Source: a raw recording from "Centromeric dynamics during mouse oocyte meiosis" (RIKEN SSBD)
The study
The collection holds confocal time-lapses of mouse oocytes in meiosis, on SUMO, PIAS ligases, Sgo2 and PP2A at centromeres, and on centromeric cohesion.

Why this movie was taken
It is one of several recordings of oocytes expressing PIAS1 (a SUMO ligase) fused to the centromere protein CENP-C and mNeonGreen; other files show mNeonGreen-CENP-C without PIAS1, presumably for comparison. The purpose is inferred, not stated. Left panel: green is the fusion, magenta is H2B-mCherry (chromosomes), as a maximum projection of 10 planes 2.7 µm apart, so depth is lost and objects can overlap. Right panel: transmitted light, middle plane only. Field 30 µm, 0.068 µm per pixel, so only part of the oocyte is seen. 59 frames, about 15 min apart, from 0 to 872.7 min; shorter events can fall between frames. The stage at the first frame is not recorded, and no treatment time is given. Whole-field jumps are probably the microscope re-centring on the chromosomes. Images are smoothed, gamma 0.8, with one fixed contrast per channel for this movie; a weak channel can show mostly background. Bleaching is uncorrected.
Question the movie was meant to answer (inferred): in an oocyte expressing this fusion, where is the green signal over time, and how do the chromosomes behave during meiosis?

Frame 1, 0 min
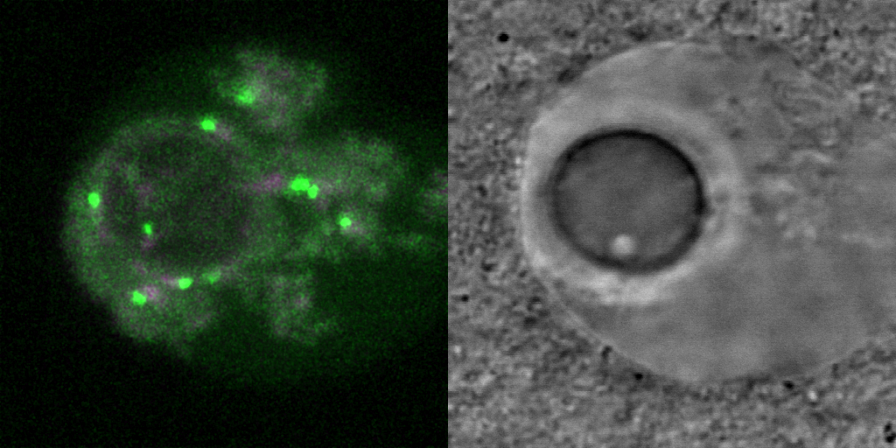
This mouse oocyte is still in prophase I arrest, with its nucleus (the germinal vesicle) intact: transmitted light shows a smooth nuclear boundary against granular cytoplasm and one large, compact nucleolus. Homologous chromosomes are held in 20 bivalents by crossovers and by cohesin, which joins sister chromatids. When Cdk1 becomes active, the envelope breaks down, the chromosomes condense and a spindle captures their kinetochores. Separase then cleaves arm cohesin so homologues part at anaphase I, while Sgo2 and PP2A protect centromeric cohesin until meiosis II.

CENP-C is a constitutive centromere protein that links CENP-A chromatin to the outer kinetochore. Fusing PIAS1 to it should concentrate a SUMO ligase there, probably to test whether excess local SUMOylation disturbs centromere function, cohesion or division.

The fusion already sits in bright foci beside H2B-labelled chromatin, several of them around the nucleolus. Only about ten foci are visible, so centromeres are probably clustered at shared pericentromeric heterochromatin, though projection overlap and limited depth also lower the count. Weaker fusion signal follows the decondensed chromatin, perhaps as protein beyond what the centromeres can hold. H2B is faint and patchy, without a complete nucleolar ring, so I would not assign a firm chromatin configuration.

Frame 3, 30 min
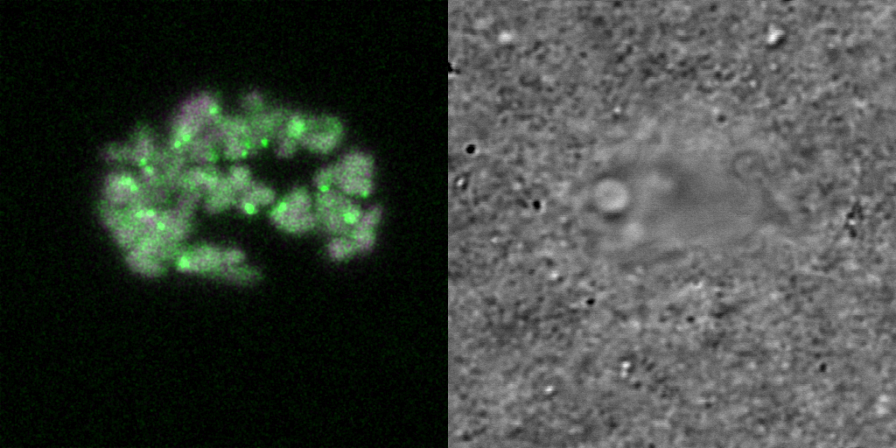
The oocyte has resumed meiosis and gone through germinal vesicle breakdown. By 15 min the nuclear boundary was losing its smooth outline and the fusion's nucleoplasmic haze had drained away, as expected if the envelope became permeable and the soluble pool diluted into the cytoplasm. The nucleolus was smaller but still intact; by 30 min it is gone, leaving a small round body that may be its remnant, and granular cytoplasm has closed in around a small clear patch of the old nuclear space. Rising Cdk1 activity probably drives all of this.

The chromosomes have condensed into thick, crowded bodies and drawn together into a loose mass, so individual bivalents cannot be resolved. Large centromere foci have given way to more numerous small ones, some paired, suggesting that the clusters are separating. The fusion now also coats the chromosome bodies, roughly doubling relative to H2B since 15 min, which is more than compaction alone should give and so suggests extra binding. Oocytes expressing mNeonGreen-CENP-C without PIAS1 acquire a similar coat just after breakdown, so PIAS1 is not needed for it. The fusion is clearly not confined to centromeres, so SUMO ligase may act along arms too.

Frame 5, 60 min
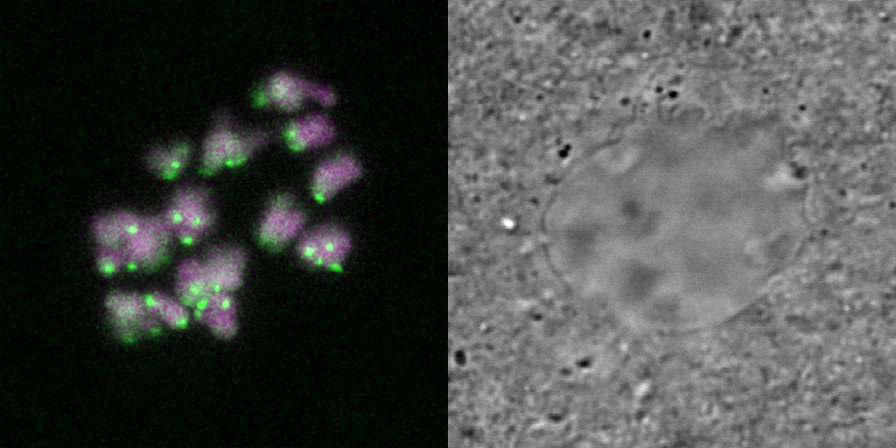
The bivalents are condensing further and separating into individual bodies, as expected in early prometaphase I. At 45 min they form a thinner, broken arc, and by 60 min about a dozen compact bodies lie with clear gaps between them; fewer than 20 implies that some overlap, remain together or lie outside the imaged depth. Growing microtubules probably help spread them, but the spindle is unlabelled.

The fusion weakens along the chromosome bodies relative to H2B while its centromere foci persist, so part of its chromatin-bound pool probably detached as Cdk1 activity rose. Many bodies have fusion on the same side, which could reflect centromere orientation, but chromosome movement or offset between channels could look the same.

The chromosomes occupy a granule-poor zone that has widened again from the small patch left at 30 min and has gained a thin edge, perhaps membrane remnants gathered around the nascent spindle. Condensed chromosomes and the lack of nucleoplasmic fusion haze argue against a re-formed nucleus.

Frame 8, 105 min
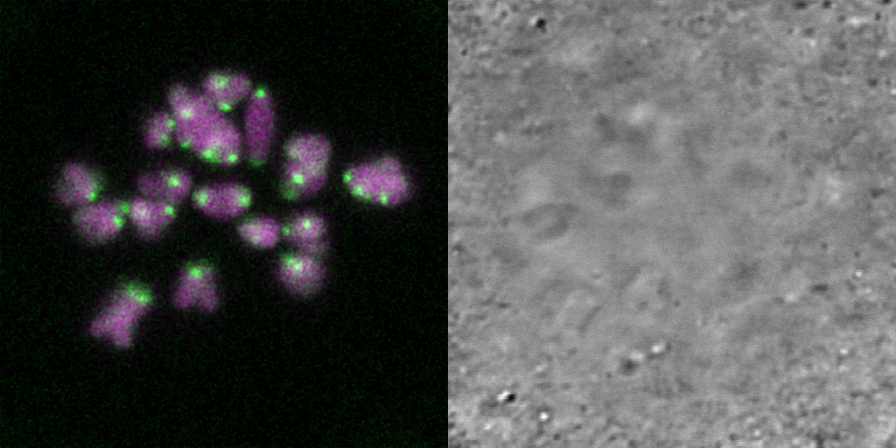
The oocyte is in prometaphase I, and its centromeres are probably being engaged by the forming spindle. At 75 min the bivalents are still crowded, most with fusion foci on the same side. By 105 min about 15 bodies are distinguishable, and many outer ones turn their foci inward while their arms point outward. In mouse oocytes, chromosomes move over the surface of a spherical early spindle (PMC12457643); kinetochores engaged with such a ball, with arms left outside, would look this way. These varied directions also make channel offset a poor explanation for the earlier one-sidedness.

A few bivalents now carry foci at opposite ends, as paired homologous centromeres would if pulled apart. Their axes differ and no plate has formed, so stable, common biorientation is not established. The fusion dims further along arms while persisting at centromeres.

The thin edge at 60 min crumples by 75 min and is gone by 90 min. The nucleus had already lost its soluble fusion by 15 min and its outline by 30 min, so this is probably the dispersal of leftover membrane around the growing spindle rather than the main breakdown of the envelope.

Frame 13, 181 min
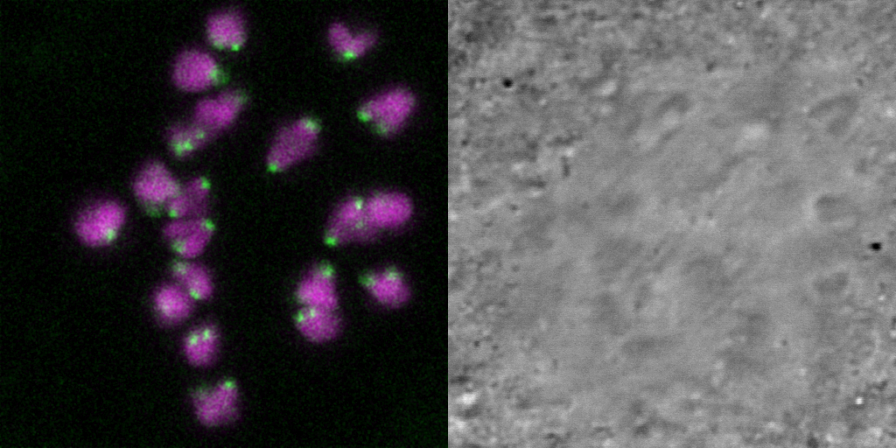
The oocyte remains in prometaphase I, and its spindle is probably pushing the bivalents to its surface while their centromeres stay attached. The bivalents spread apart through 150 min. The interior then clears, and by 181 min they form a row on one side and an arc on the other, with one bivalent left between. Mouse oocytes commonly form such a "prometaphase belt" around the spindle before chromosomes align (PMC12457643), and this could be one seen obliquely. About 20 bodies are now distinguishable, so the earlier low counts probably reflected crowding.

Most outer bivalents still turn their fusion foci inward, which strengthens the microtubule-ball reading. The lone inner bivalent and a few in the row hold foci at opposite ends along a similar slanted axis, hinting at a shared spindle axis. Many others keep both foci on one side, so biorientation is incomplete.

The fusion on the arms has fallen to about half its level at 105 min, leaving mainly centromere foci. Those foci keep their contrast and H2B stays steady, so general bleaching is a poor explanation; the arm-bound pool is probably detaching or exchanging away.

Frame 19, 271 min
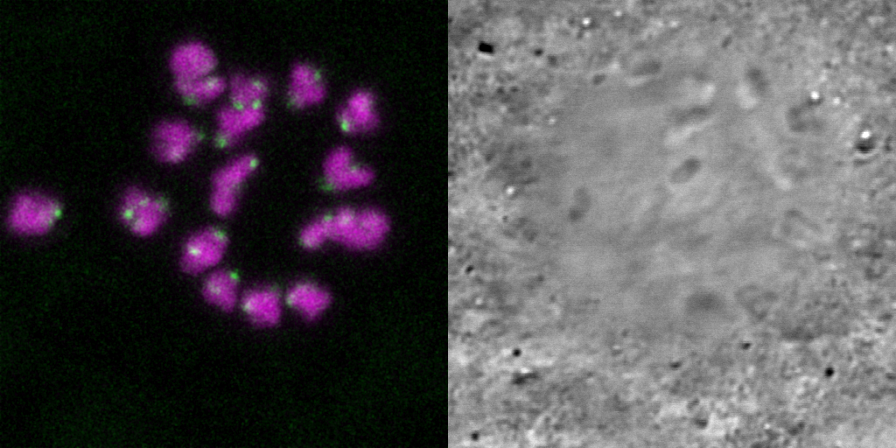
The oocyte is still in prometaphase I, and its bivalents are gaining biorientation without yet forming a plate. From 196 to 226 min, many are stretched with fusion foci at opposite ends along a similar slanted axis. This pattern is now much commoner than the few cases at 181 min, so homologous centromeres are probably being pulled toward opposite poles of an increasingly bipolar spindle.

The group draws together but opens again into a ring, clearest at 271 min, around a chromosome-free centre within a granule-poor zone. This supports a belt around the spindle, probably seen obliquely. The shared axis is less obvious by then; spindle tilt toward the viewer could hide it, but lost or corrected attachments are also possible.

A few bivalents remain outside, some with foci facing the group, as expected if their centromeres are poorly bioriented. In mouse oocytes, stable attachments take hours, so this alone does not show a PIAS1 effect. No homologues have visibly separated.

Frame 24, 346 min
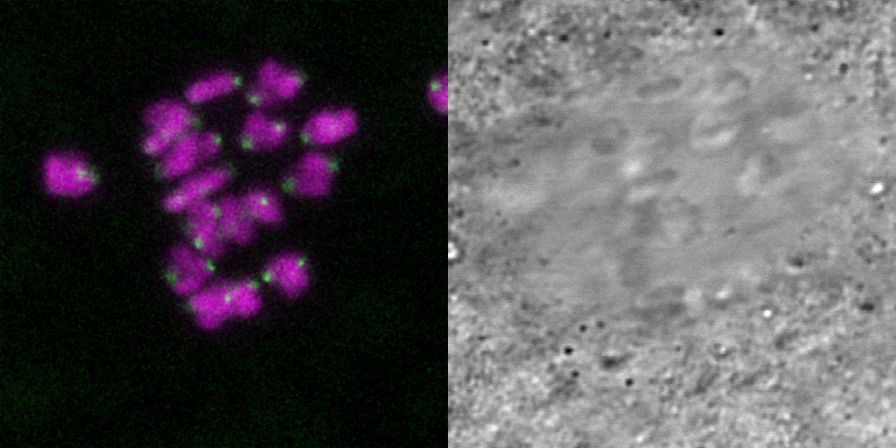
The oocyte is in late prometaphase I, and its bivalents are biorienting along a bipolar spindle but have not yet formed a tight plate. The ring persists through 301 min, then fills and closes into a broad, loose band, still about 11 µm deep along the spindle at 346 min. By 331 to 346 min most bivalents hold fusion foci at opposite ends along one slanted axis, and many are stretched along it, as expected if homologous centromeres are pulled toward opposite poles while crossovers and arm cohesin resist. The granule-poor zone now lengthens along roughly the same axis, supporting a bipolar spindle lying closer to the image plane. Rotation of the belt toward side view probably contributes too, which favours tilt as the reason the axis faded at 271 min.

Two bivalents lie beyond opposite sides of the band, probably near the poles, with foci facing it. From 316 min, when the second is first visible, they stay roughly 26–29 µm apart while the band shifts between them, nearing one by 331 min and the other by 346 min. Neither has congressed; one movie cannot attribute this to PIAS1.

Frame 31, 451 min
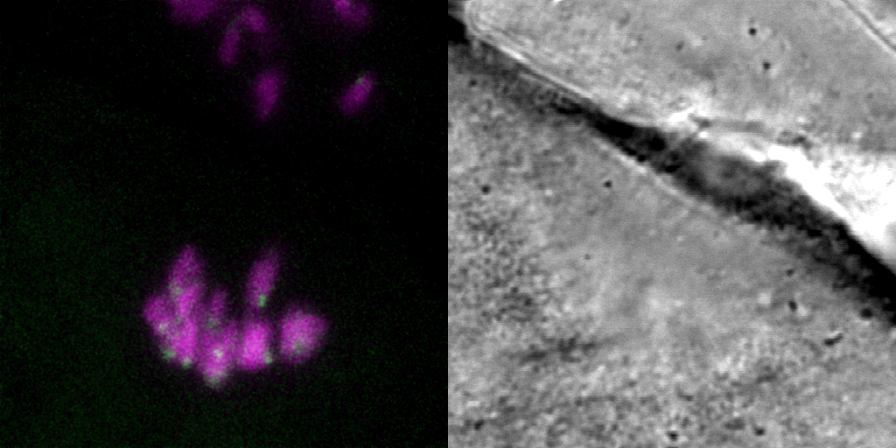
The oocyte has completed anaphase I and is separating its first polar body. Most bivalents held fusion foci at opposite ends along an elongated, fibrous spindle, and by 406 min they had drawn into a compact, slanted plate about 6 µm deep along it, half the depth at 346 min. One bivalent still lay 14–17 µm away, probably near a pole, and a faint blur opposite it may be a second. By 421 min the bivalents had split into many smaller bodies in two groups, so separase had presumably cleaved arm cohesin. The mouse oocyte checkpoint is known to tolerate rare misaligned bivalents (PMC3898714). The stray probably joined the nearer group; whether its homologues separated is unclear.

By 436 min a furrow lies between the groups, and by 451 min a deep cleft separates the oocyte from what is probably the polar body. In the retained group many fusion foci lead poleward while arms trail. A V-shaped chromosome in the other group fits sister chromatids joined at the centromere, as Sgo2–PP2A protection predicts.

From 421 to 451 min a fusion haze returns to the chromosomes, more than doubling relative to H2B while foci dim. Falling Cdk1 activity may let released fusion rebind. The fusion does not block homologue separation or cytokinesis here.

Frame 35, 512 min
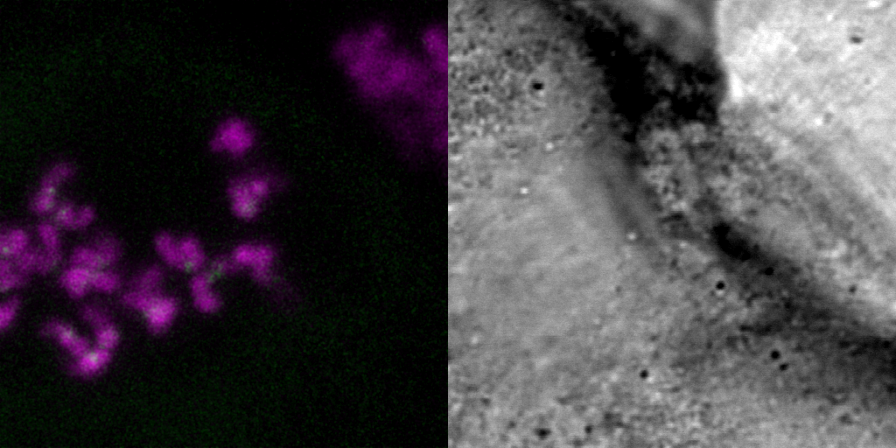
The oocyte has passed from telophase I into what is probably prometaphase II without rebuilding a nucleus. Its retained chromosomes gather into a compact crescent by 466 min, with several fusion foci on the poleward edge, and stay clustered through 481 min. They loosen by 497 min and scatter abruptly by 512 min, probably as the first spindle gives way to a second under renewed Cdk1 activity; a rotated view may exaggerate the spread. The fusion haze that coated them at 451 min weakens and is almost gone by 512 min, as expected if rising Cdk1 releases it again, while foci have dimmed to about a quarter of their prometaphase I contrast. The absence of decondensation fits meiosis II starting without DNA replication.

Many chromosomes are now V-shaped or forked, with weak fusion foci near the junction in several. This fits sister chromatids still joined at their centromeres, strengthening the case that centromeric cohesion survived anaphase I despite the fusion. Crowding prevents excluding single chromatids.

The polar-body chromosomes merge into a blurred mass, but two lag between the groups through 497 min. The two isolated bodies at 512 min are probably these; projection leaves unclear which cell holds them.

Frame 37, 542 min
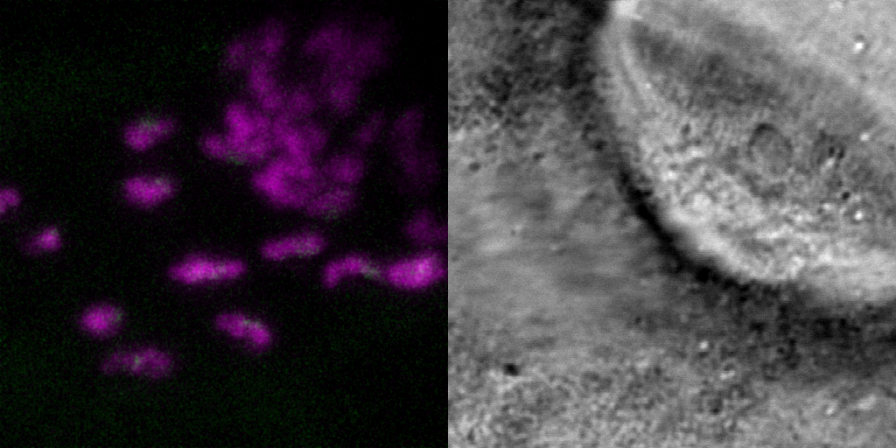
The oocyte is in prometaphase II, with its chromosomes probably engaging a second spindle but not yet aligned. The V-shaped and forked chromosomes become narrower, and by 542 min many are elongated along roughly similar axes, with streaks running a similar way in the granule-poor cytoplasm. Several carry weak fusion foci near their middle, and one has a focus between two lobes. This is the shape expected of telocentric sisters joined at their centromeres, arms extending apart, as spindle forces pull on them. Some smaller bodies could be single chromatids or end-on views, so intact cohesion is not shown for every chromosome. Only about a dozen are distinguishable outside the polar-body mass; others probably lie beyond the field or imaged depth.

The polar-body chromosomes now resolve as separate condensed bodies, so their earlier blur may have been depth and crowding rather than fusion or decondensation. The two lagging bodies can no longer be traced, leaving their fate unknown.

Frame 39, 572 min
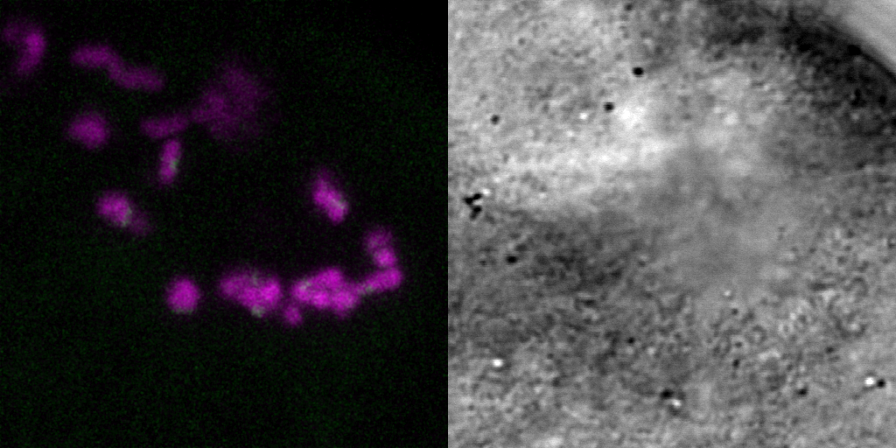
The oocyte remains in prometaphase II, and its chromosomes are being rearranged, probably around the second spindle, without yet forming a plate. The similarly oriented chromosomes seen at 542 min give way to more varied axes. By 572 min several chromosomes crowd into a row while others are spread in an arc, leaving a nearly chromosome-free interior that partly matches a granule-poor zone, streaked at 557 min. This resembles the belt of meiosis I, so spindle microtubules may again be holding chromosomes at their periphery; cell rotation could also change the apparent pattern.

Weak fusion foci persist near the middle of several two-lobed chromosomes, consistent with sisters still joined at centromeres. Some small bodies remain ambiguous between single chromatids and end-on views.

The polar body leaves the transmitted plane as the view shifts. The blurred chromosome mass is probably its set, now near the limit of the imaged depth, so its dimming is not evidence of degradation.

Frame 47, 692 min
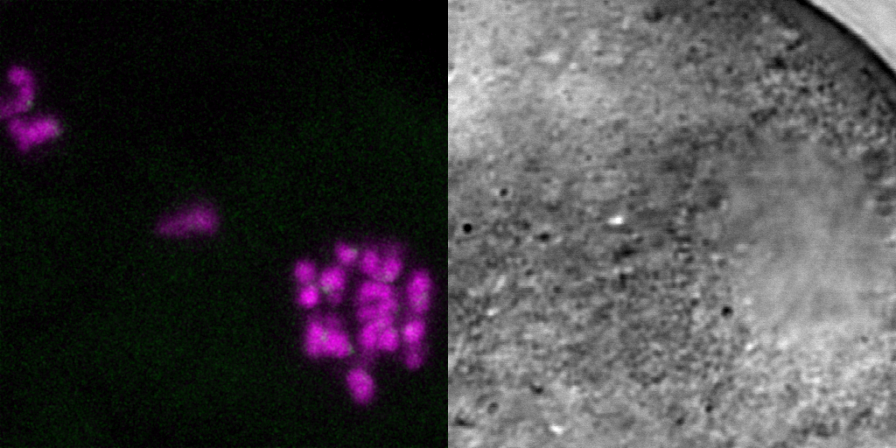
The oocyte is gathering its chromosomes into a metaphase II-like arrangement, probably as sister kinetochores attach to opposite poles of the second spindle. The belt collapses inward by 617 min, and outlying chromosomes join by 647 min, when many chromosomes lie nearly parallel along one slanted axis, several with weak fusion foci near their middle. Bioriented sisters joined at centromeres would look this way, with arms extending along the spindle.

By 677 min that axis is lost and chromosomes spread into a ring, then a rounded group by 692 min partly overlapping a rounded, granule-poor zone. The spindle has probably turned so its equator is seen face-on, though renewed disorder is possible. Foci between paired lobes and the absence of two separating groups suggest that centromeric cohesion still holds most sisters, without excluding some single chromatids.

A lone chromosome approaches the group, from about 22 µm away at 662 min to 13 µm at 692 min, roughly 0.3 µm per minute in projection, as a late chromosome drawn toward the spindle would; depth rotation could mimic part of this. Others stay about 27 µm away and could be unaligned or polar-body chromosomes. The fusion therefore does not prevent chromosome gathering, but complete alignment is unproven.

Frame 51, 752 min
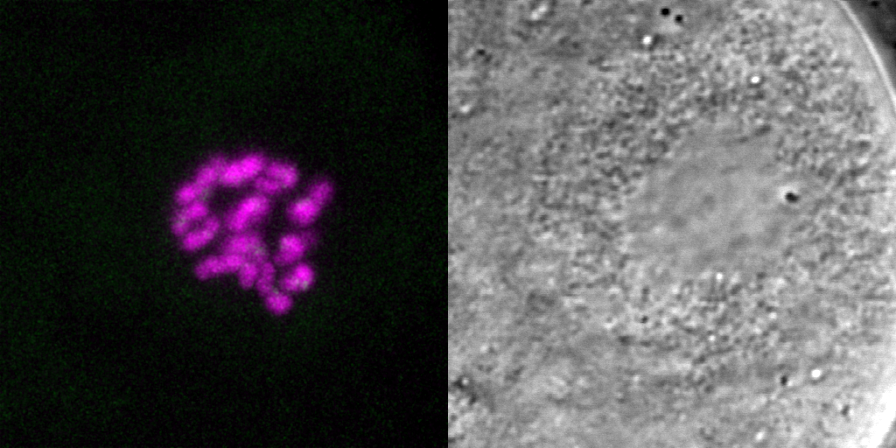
The oocyte remains in meiosis II, holding its chromosomes around what is probably a spindle seen nearly end-on, with no anaphase. The group is neither dispersing nor splitting, but chromosomes keep changing axis: several lie parallel as rods at 722 min, their directions vary more by 737 min, and by 752 min they form a ring with a few inside. The rounded granule-poor zone now largely overlaps them, which supports the end-on reading. Such a view hides whether they form a flat plate, so ongoing attachment correction and simple spindle rotation both remain possible.

The lone chromosome continues to about 9 µm from the group at 707 min and probably joins it by 722 min, suggesting late congression. A separate body farther out fades from view by 737 min, likely by leaving the imaged depth.

Fusion foci are weak but distinct, about ten at 752 min on or between lobes, some as close pairs as expected of joined sister centromeres. Their contrast has changed little since about 540 min, so the earlier loss from centromeres has largely levelled off, which steady bleaching alone would not predict. Metaphase II arrest would be normal in an unfertilised oocyte, but this is not yet demonstrated.

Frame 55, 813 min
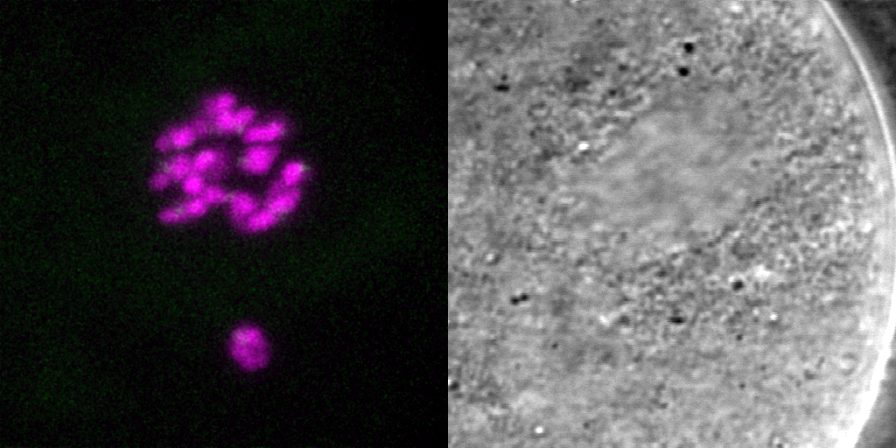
The oocyte stays in meiosis II, with most chromosomes probably bioriented on the second spindle, which swings from end-on toward side view and partly back. From 767 to 797 min the ring gives way to nearly parallel rods along one slanted axis, while the granule-poor zone lengthens and becomes streaked along much the same axis. Chromosomes and zone turning together favour spindle rotation over lost attachments. Yet even in this more lateral view the chromosomes form a broad, staggered band, so tilt or incomplete alignment remains; by 813 min the ring partly returns.

No two groups separate, as expected if separase is still restrained and centromeric cohesion holds. One outer rod carries a fusion focus at its outward end at 797 and 813 min, which could mark a single chromatid or a poorly bioriented chromosome.

A compact H2B body appears faintly beside the group at 782 min, then brightens and moves away. It probably entered from another depth, and could be an unaligned chromosome or polar-body chromatin.

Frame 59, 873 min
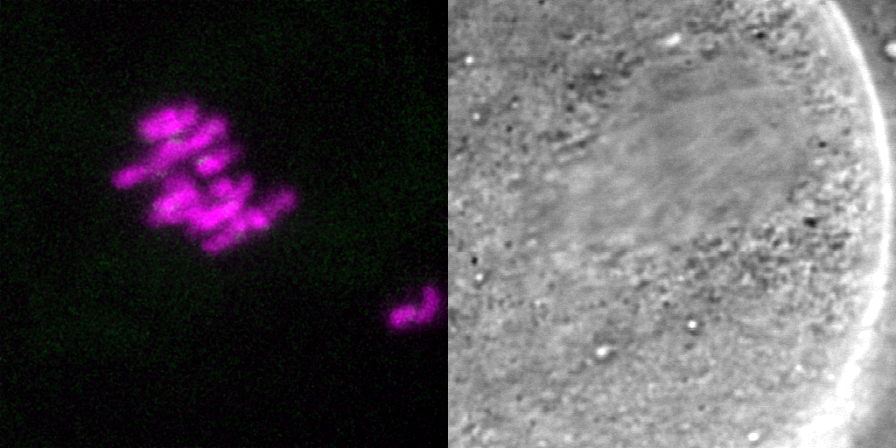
The oocyte ends the recording in what is probably metaphase II, with most chromosomes bioriented across a bipolar spindle and still no anaphase. The end-on ring persists through 843 min, resolves into parallel rods by 858 min and narrows to a slanted band by 873 min. The band crosses the middle of an elongated, fibrous granule-poor zone, with its rods lying along the zone's axis. This side view strengthens spindle rotation as the explanation for the recurring rings, although some rods protrude, so the plate is uneven.

Faint fusion near the middle of several rods and the lack of separating groups fit sisters still held by centromeric cohesion, with separase restrained as in normal arrest; single chromatids remain possible.

The lone body turns from round to elongated, then bent and two-lobed, near the oocyte edge. It is probably one or two condensed chromosomes, either left off the spindle or in the polar body at another depth.

Thus the fusion, detectable only weakly at centromeres by now, did not prevent either spindle from organising chromosomes here; judging subtler effects requires the controls.

